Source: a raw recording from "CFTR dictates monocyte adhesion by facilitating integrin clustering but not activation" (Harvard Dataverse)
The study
CFTR is the protein mutated in cystic fibrosis. The authors study its role in monocyte adhesion and in the behaviour of integrins, the adhesion receptors. The collection holds flow-chamber recordings from three experiment days, with or without the chemokine CCL2 and with 0, 10 or 50 µM CFTR inhibitor.

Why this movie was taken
It is one of several short 'Adherence' fields from 8 September 2022, here with 50 µM inhibitor (compound and timing not recorded) and no CCL2 (inferred from labels). 'Adherence' names the assay, not each cell's behaviour. The paper describes a chamber coated with P-selectin and ICAM-1. Monocyte source, shear stress and time since perfusion began are unknown. Single panel, transmitted light with DIC-like relief; nothing is fluorescently labelled, so integrins cannot be seen. Dark bands at top and bottom appear to be channel walls. Flow runs right to left (inferred). The 30 raw frames are 0.1 s apart (inferred), 0 to 2.9 s; about 0.97 µm per pixel (inferred). Fixed contrast, no registration or shading correction. The clip is short and cell density differs between fields.

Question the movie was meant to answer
How do monocytes given CFTR inhibitor without CCL2 behave on the coated surface under flow?

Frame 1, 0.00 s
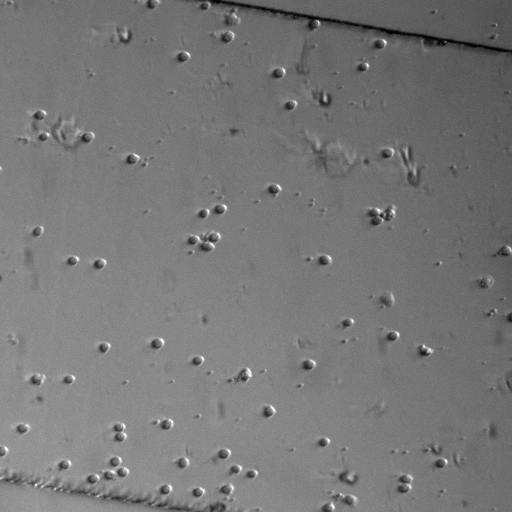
These monocytes are being tested on the first steps of leaving the bloodstream, with a coated channel floor standing in for inflamed endothelium. In leukocyte adhesion generally, P-selectin binds PSGL-1 on the cell through bonds that form and break quickly, so flow rolls the cell along. Firm arrest on ICAM-1 needs β2 integrins (LFA-1, Mac-1) to shift from a bent, low-affinity form to an extended, high-affinity one. Chemokines such as CCL2 normally trigger that shift through G-protein signalling. Here CCL2 is absent and CFTR, an anion channel, is inhibited, so the question is whether monocytes keep moving on selectin tethers or stop without the chemokine cue.

At this instant several dozen cells lie scattered between the channel walls, most of them single, with a few pairs and small clusters that could reflect cell–cell capture or clumping before perfusion. Nearly all are compact and round, without obvious spreading or a leading edge, which fits rolling or recently arrested cells equally well. A few are rough and granular, perhaps damaged or carrying attached platelets or debris. One frame cannot separate rolling, arrested and drifting cells; displacement along the flow over the coming tenths of seconds will, although integrin state itself remains unseen.

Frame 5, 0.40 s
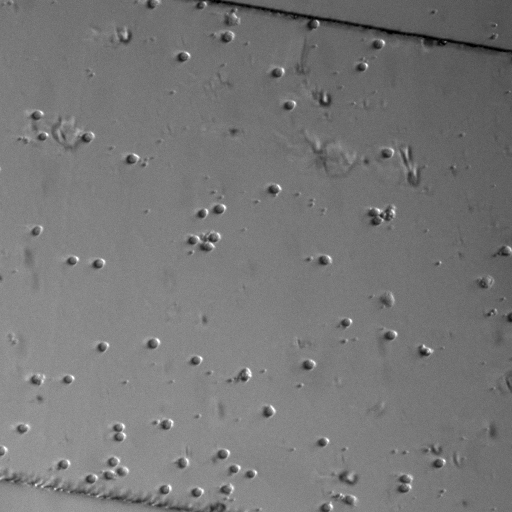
Many of these monocytes are slipping slowly downstream, probably rolling on selectin, while others hold firm against the flow. Over 0.4 s a good share of the single round cells creep downstream by about a tenth of their diameter, some by a fifth. The fastest, a lone cell in the lower half of the channel, covers roughly a third and seems to speed up after a slow start. Surface debris stays put, so this is true cell movement.

Such slow travel beside stationary neighbours suggests tethering rather than free drift, though shear is unknown. P-selectin–PSGL-1 bonds probably form at the leading edge and break at the trailing edge, making speed vary between cells and from moment to moment.

Several single cells and the tight clusters show no clear displacement. They could be integrin-arrested on ICAM-1, pausing on selectin bonds, or stuck non-specifically; 0.4 s is too short to tell. Within this field, the mixture cannot be attributed to CFTR block.

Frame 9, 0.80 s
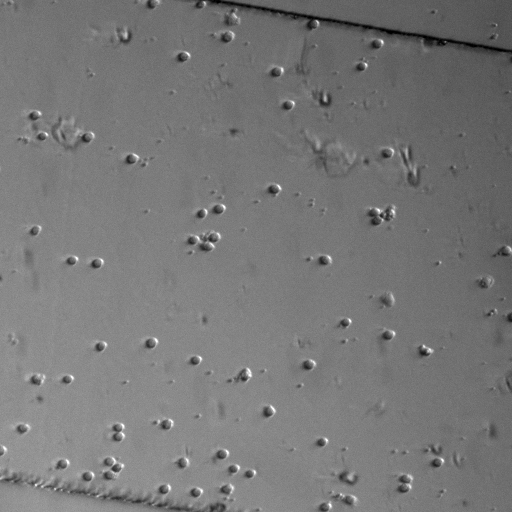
The three monocytes beside the lower wall rearrange: one holds its place while its two neighbours shift downstream by about 0.4 of a cell diameter. The trailing cell also swings across the stream by a similar distance, which flow alone would not readily do. Both move fastest at 0.4–0.6 s, at roughly 20 µm/s, then almost stop as the group packs together. Probably some bonds to the floor let go and the cells were caught again by remaining tethers, or the anchored cell deflected and held them by contact. The trailing cell ends up angular, with a short point drawn out upstream, as a taut rear attachment would produce, though squeezing by its neighbours could also deform it. So clusters are not all fixed units. A single cell close by surges downstream and away from the wall about 0.1 s later, so a brief local flow disturbance cannot be excluded.

Elsewhere, many single monocytes still creep about a tenth of a diameter, consistent with continued selectin rolling. Others, and the two tight clusters mid-channel, have not measurably moved over 0.8 s, so brief pauses explain them less easily, though integrin arrest and non-specific sticking remain indistinguishable. No cell visibly lands, detaches or spreads.

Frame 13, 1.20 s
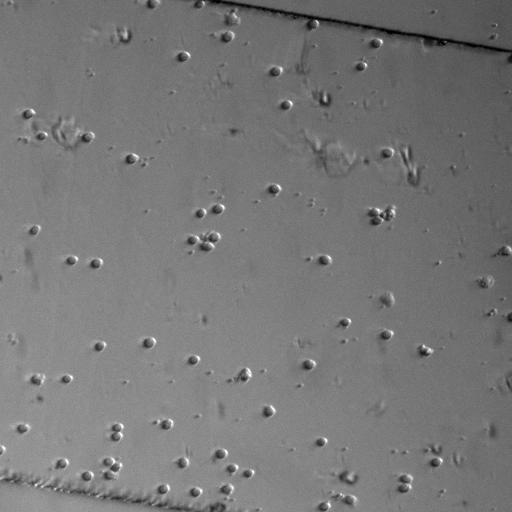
A monocyte at the downstream end of the field makes a stop-and-go jump. It travels about half a cell diameter downstream, with most of the distance covered in a single 0.1 s step at 0.9–1.0 s (roughly 40 µm/s), and then slows to a creep. A neighbour less than two diameters away barely moves, so a flow surge is an unlikely cause. More probably, load-bearing selectin bonds at its trailing edge broke and others, existing or new, caught the cell. In neutrophils rolling on P-selectin, each tether break gives such a microjump (PMC4928115). Release from a weak non-specific contact would look similar.

Elsewhere, many single cells creep up to about a fifth of a diameter, and one touching pair near the lower wall moves downstream together, the cell nearer the wall leading and so starting to turn the pair. Contact with another cell therefore does not by itself mean anchorage. The nearby trio has largely settled, its two mobile cells still shifting slightly. One cell creeps into the field from upstream beside the upper wall.

The upstream mid-channel cluster and several single cells have now held for 1.2 s, and the downstream cluster has shifted by no more than a few hundredths of a diameter. This favours firm attachment, though it does not show that integrins provide it.

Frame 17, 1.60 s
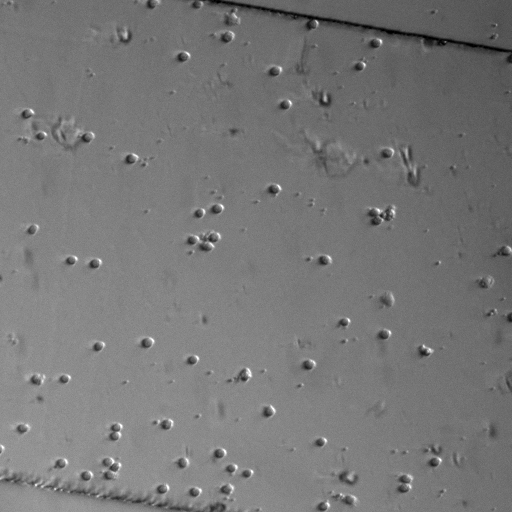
The monocytes continue in two coexisting states, slow downstream creep and firm holding, and no cell makes a clear jump this time. The faster movers, including one upstream in the lower half of the channel and one near a rough, stationary cell downstream, advance about a fifth of a diameter in small steps. Many others cover roughly a tenth. This fits frequent small exchanges of selectin bonds, but stretching of membrane tethers could also give slow creep, and rotation, which would mark true rolling, is not resolved.

The two touching pairs toward the lower wall now differ: the downstream pair edges along, its wall-side cell still leading, while the upstream pair holds. Attachment to the floor, rather than pairing itself, probably sets this difference, though local flow could contribute.

Several round single cells, the upstream mid-channel cluster and most of the downstream one have resisted flow for 1.6 s without visible spreading, with only two cells of the downstream cluster slipping by about 0.5 µm in all. Stable attachment therefore persists without added CCL2, but integrin arrest cannot be distinguished from non-specific sticking.

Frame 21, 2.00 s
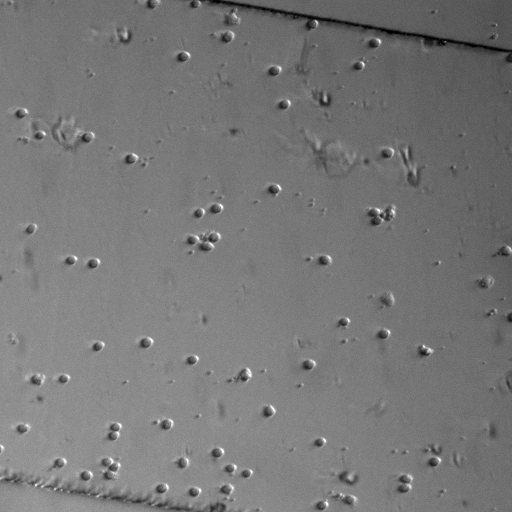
A single monocyte at the downstream end of the field, the same cell that jumped earlier, breaks from its slow creep and glides about half a cell diameter in 0.4 s. This time the travel is spread over successive 0.1 s steps, fastest at 1.8–1.9 s, and it never stops. Several selectin bonds probably fail and re-form in quick succession, or a membrane tether lengthens under drag. Its nearest neighbour moves only about a tenth of a diameter and another monocyte a few diameters upstream holds, so their grip on the floor probably differs more than the flow does, though a local difference in shear or coating could contribute.

Elsewhere, one cell toward the lower wall advances about a fifth of a diameter, and many others move a tenth or so. The downstream touching pair still creeps and slowly pivots, while the upstream pair and the upstream mid-channel cluster hold; two cells of the downstream cluster have slipped only about a twentieth of a diameter since the start. After 2 s, the holding cells still show no spreading, so arrest cannot be assigned to integrins.

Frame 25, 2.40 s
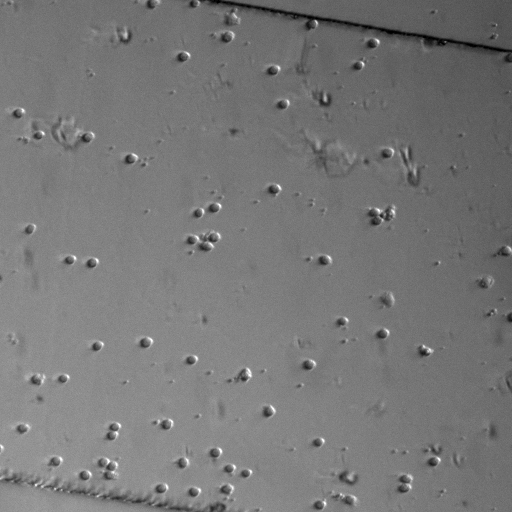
The monocytes beside the lower wall rearrange again, supporting an intermittent, bond-by-bond grip. Two cells of the trio move downstream by about a quarter to a third of a diameter, mostly in the first 0.2 s, and then creep, while the third still holds. Their settled state was therefore only a pause. As it slips, the trailing cell loses its drawn-out upstream point and rounds up, which fits a loaded rear attachment letting go, though release from squeezing between its neighbours would look similar. Remaining bonds probably took up the load, with contact against the anchored cell perhaps helping. A nearby single cell covers about a third of a diameter more evenly, fastest slightly later and drifting a little off the wall, so one shared surge explains the trio's early step poorly.

The monocyte that glided at the downstream end slows to roughly a quarter of a diameter without stopping, showing that its speed varies on one surface. Several others creep a tenth to a fifth. The upstream mid-channel cluster, the upstream touching pair and several single cells hold, still round at 2.4 s, while two cells of the downstream cluster continue a barely detectable slip. Attachment of the holding cells is durable on this timescale, but integrin engagement remains unproven.

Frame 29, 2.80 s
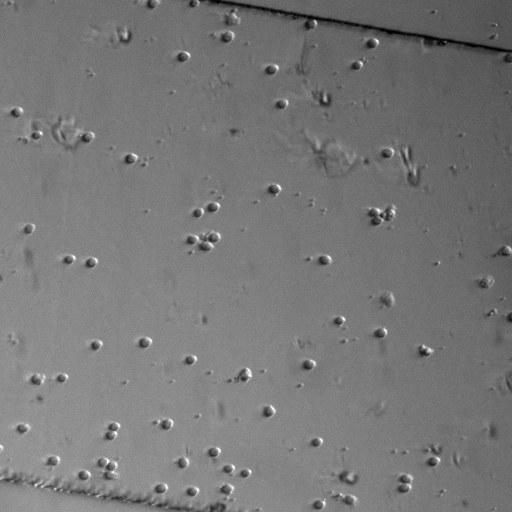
The monocytes stay in the two coexisting states, and creep is the only motion this time: no cell jumps, lands or detaches. The fastest, a cell upstream of mid-field in the lower half, advances about a quarter of a diameter after creeping very little for most of the earlier recording. A single cell by the lower wall and two near the downstream end cover about a fifth or slightly less. Many others cover a tenth or so. Individual cells therefore change pace on one surface, which fits bonds being exchanged a few at a time, or tethers lengthening under drag. The earlier jumps need only a stronger version of this: in neutrophils rolling on P-selectin, the break of a single load-bearing tether is enough to jolt a cell forward (PMC4928115).

The trio beside the lower wall has settled again, and the downstream touching pair still edges along. The upstream pair, the upstream mid-channel cluster and several single cells hold, still round after 2.8 s; two cells of the downstream cluster have slipped about 0.8 µm in all.

Attachment without added CCL2 therefore ranges from creeping to firm holding under inhibitor. Integrin activation could explain the holding cells, but so could non-specific sticking, and only comparison fields can show what CFTR block changes.

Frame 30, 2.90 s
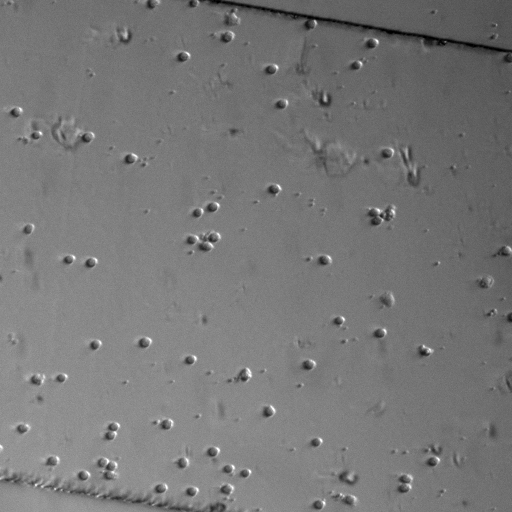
The monocytes barely change in this last 0.1 s. At most, a few creeping cells, including one above the lower wall and one in the lower half of the channel, edge downstream by under a tenth of a diameter. The upstream cluster, the upstream pair and other holding cells stay put and remain round, and nothing jumps, lands or detaches, so both states persist to the end.

Over the whole clip the creeping cells average about 2.5 µm/s on the inferred scale, most between 2 and 4 µm/s and the fastest about 8 µm/s. That is far below the hundreds of µm/s calculated for free cells in another selectin flow chamber at 0.5–1.5 dyn/cm² (PMC5663538), so these cells are held by something, and selectin-supported rolling is a reasonable reading although shear here is unknown. Occasional jumps probably mark one or more load-bearing tethers giving way.

Under inhibitor and without added CCL2, many of these monocytes therefore keep slipping while others hold for nearly 3 s. Whether CFTR block shifts that balance through integrins needs comparison fields, and longer recordings would test how durable the holding is.

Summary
P-selectin on the floor probably slows these monocytes through short-lived PSGL-1 bonds. ICAM-1 can hold them firmly once integrins activate, but neither bond type is visible here. From 0 to 2.9 s the monocytes show two coexisting behaviours. Most single round cells, about thirty, creep downstream, typically by half to one diameter over the clip (about 2.5 µm/s) and in the fastest case by about two. About fifteen smooth single cells, the upstream touching pair and the upstream mid-channel cluster hold, without measurable movement. Two cells of the downstream cluster edge forward a little under a tenth of a diameter.

Creep is punctuated by bursts. The trio by the lower wall rearranges at 0.4–0.6 s and again at 2.0–2.2 s; between the two its trailing cell stays drawn out to an upstream point, then rounds up as it slips. One downstream cell jumps at 0.9–1.0 s and glides at 1.6–2.0 s. Probably one or more load-bearing tethers fail and others catch the cell, as single tether breaks do in rolling neutrophils (PMC4928115). One cell edges into the field from upstream beside the upper wall, and another creeps largely out of view at the downstream edge. No cell is seen landing from the stream, detaching or spreading.

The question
The movie answers this partly. With inhibitor and no added CCL2, most monocytes creep slowly along the coated floor, while a substantial minority hold. Comparing 0.00 with 2.90 s shows the division best, and 0.80, 1.60 and 2.40 s show that most cells keep the same behaviour throughout. The creep fits selectin-supported rolling, although rotation is unresolved and tether stretching is possible. Holding could reflect integrin arrest, non-specific sticking or attachment formed before recording. Integrin arrest would not strictly require CCL2, because P-selectin engagement itself can extend β2 integrins in neutrophils (PMC9692129). Two uninhibited fields without CCL2 from the same day show a similar mixture, with typical creep of about 3 µm/s, against 2 to 3 µm/s in this and two other inhibited fields. In one uninhibited field with CCL2 nearly all cells hold. So inhibitor makes no obvious difference without the chemokine, but these are few fields of differing density, with no known shear, adhesion-blocking control or integrin readout, and 2.9 s is too short to establish lasting arrest.

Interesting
First, creeping and holding cells coexist within a few diameters, and most keep their state. This could reflect differences in monocyte subset, PSGL-1 or integrin activity, or patchy coating. I am confident of the pattern, not the cause. Longer tracking followed by CD14/CD16 and activation-sensitive integrin staining, with P-selectin and β2-integrin blockade, would test it.

Second, the downstream touching pair pivots while staying in contact: the cell nearer the lower wall advances about 0.8 of a diameter, its partner about 0.4. Unequal floor bonds could cause this, with cell–cell adhesion, perhaps L-selectin–PSGL-1, keeping them together. The pivot is clear, but true adhesion is uncertain. L-selectin blockade and faster imaging would help.

Third, the rough, granular cells stay put from 0 to 2.9 s. They may be dying, carrying platelets or stuck non-specifically. I am fairly sure they hold, but their identity is a guess. Viability dye, CD41 staining and an uncoated or albumin-blocked floor would separate these possibilities.

